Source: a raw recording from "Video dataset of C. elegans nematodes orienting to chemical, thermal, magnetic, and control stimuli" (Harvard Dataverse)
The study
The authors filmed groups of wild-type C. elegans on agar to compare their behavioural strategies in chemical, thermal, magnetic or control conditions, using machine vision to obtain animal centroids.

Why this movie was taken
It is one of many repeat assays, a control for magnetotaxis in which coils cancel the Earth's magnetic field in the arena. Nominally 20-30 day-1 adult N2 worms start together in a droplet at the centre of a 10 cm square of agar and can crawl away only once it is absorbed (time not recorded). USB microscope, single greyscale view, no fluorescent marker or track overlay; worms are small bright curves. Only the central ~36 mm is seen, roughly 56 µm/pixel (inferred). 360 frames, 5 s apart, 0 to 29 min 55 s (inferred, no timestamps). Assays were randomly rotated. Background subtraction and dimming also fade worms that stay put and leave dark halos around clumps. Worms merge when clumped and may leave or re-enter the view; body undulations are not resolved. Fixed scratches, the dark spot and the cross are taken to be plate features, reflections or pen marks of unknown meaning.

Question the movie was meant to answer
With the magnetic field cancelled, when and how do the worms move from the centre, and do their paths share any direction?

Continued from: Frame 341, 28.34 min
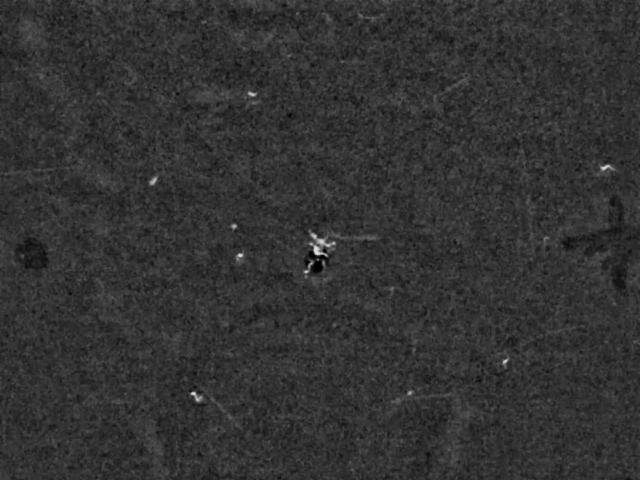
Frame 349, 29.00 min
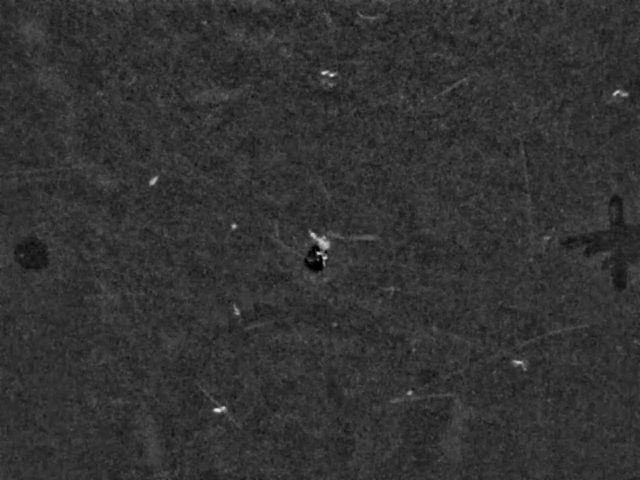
The clump pushes one more worm onto the agar while travellers outside run, stall and reverse independently. The body across the dark patch pulls clear by 28.75 min and skirts the group at about 0.15 mm/s. It grows faint by 28.92 min and is only a thin strand about 3 mm out at 29.00 min, so it is probably still leaving. The others draw together again, probably still held by moisture or contact.

The opposite runner keeps an arcing run at about 0.11 mm/s, staying nearly 10 mm from the release site. The cross-side worm crawls inward, pauses, then nearly retraces its path at up to 0.17 mm/s, consistent with a reversal. The fresh leaver stalls until 28.59 min before moving again. The newest leaver turns from its outward line to roughly 5.5 mm out. The edge runner leaves view, and probably re-enters by 28.92 min.

Three late courses lean toward the cross side, but one follows a reversal and two other worms head away or across; this is no sustained common heading.

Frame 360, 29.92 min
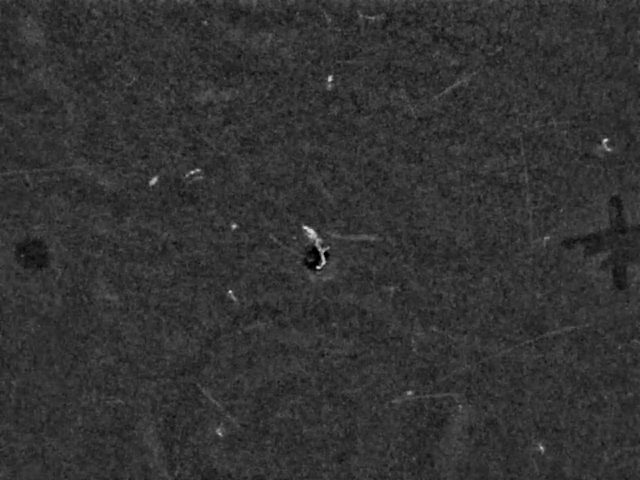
The recording ends with worms still leaving in ones and twos, each steering independently. The latest leaver has left the group: it is faint but visible about 4 mm out by 29.17 min, then runs away from the cross at about 0.14 mm/s from 29.34 min, reaching roughly 8 mm.

The cross-side worm runs outward on the other side, averaging about 0.09 mm/s and ending between 16 and 17 mm; its course is nearly perpendicular to the leaver's. The edge worm advances along the view's edge, stalls or backs up after 29.50 min, then bends into a hook, as in a turn. The other three gain little ground, probably reversing and turning.

At the release site, bodies stretch into a branched chain about 2.5 mm long across the dark patch. Some worms thus remain active but together at 30 min, probably through residual moisture or contact. The six worms outside lie almost evenly around the release site. Staggered exits, local turning and scattered bearings show no common heading, though one plate with few leavers cannot exclude a weak bias.

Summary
These adult worms crawl by alternating dorsal and ventral body-wall muscle contraction, but need grip on the agar. Through about 14 min most stayed in one active, shape-changing clump, probably held by residual water and perhaps by contact. A single worm left at 4.42 min and ran outward at about 0.22 mm/s. A second emerged by 12.00 min, lingered, and very probably rejoined the clump. Two more came out at about 14.17 min; one travelled far, while the other doubled back to the clump by about 17.50 min. Two more emerged around 19.08-19.50 min, met, and parted; one of these crawled back by 20.75 min. Others came out around 21.33-21.59 (two), 24.84, 26.75 and 28.75 min, while the clump repeatedly opened and closed. Outside, worms mixed runs, typically 0.1-0.2 mm/s, with pauses, probable reversals and sharp turns, as in the local search known after food removal. By 29.92 min six worms were scattered around the release site, and others still formed a branched chain there. Residual moisture remains an inference, because the liquid was never visible.

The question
The movie answers this partly. When and how worms leave is fairly clear: mostly after 14 min, in ones and twos, through repeated emergence and return. Two other no-field plates also held one clump until roughly 15-17 min, but a third had worms out from the first frame, so the timing is not fixed. No shared direction is evident. Early exits favoured the cross side, yet the nine bearings at about 5 mm out are too scattered to differ from chance (mean vector about 0.33), worms moving at the same moment were aligned no better than random headings, and the six final bearings nearly cancel (0.08). This fits undirected dispersal but cannot exclude a weak bias. Few worms left, some identities were lost, some left view, and shared exit points and encounters make paths non-independent. One no-field plate, without an Earth-field comparison, cannot show what cancelling the field does.

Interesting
1. Freed worms return. The doubling-back worm and the lingerer merged with the clump by 17.67 min, and another crawled back at 20.50-20.75 min; a worm briefly outside at 27.67-28.25 min is less certain. Capillary trapping, chance local search or attraction could bring them back; I am fairly sure of re-entry, unsure of cause. N2 hermaphrodites are attracted by indole ascarosides, which *daf-22* mutants lack (PMC3254649). Test with marked worms, varied agar dryness, and *daf-22* animals.

2. Exits sometimes come in pairs (14.17, 19.08-19.50 and 21.33-21.59 min). A failing water film or contact arousal could explain this, as could chance; confidence is low. Compare exit intervals with a random model across plates, and test touch-insensitive *mec-4* mutants.

3. Worms sharing one release behave differently at one moment: at 25.50 min two had been running while another turned, yet that lingerer ran by 27.42 min. Time since gaining traction, or internal state, might set this, but turns drawn at random from a falling rate can mimic state switches (PMC12310198). The changes of behaviour are fairly certain, distinct states are not. Track single worms at high resolution, aligned to exit time.

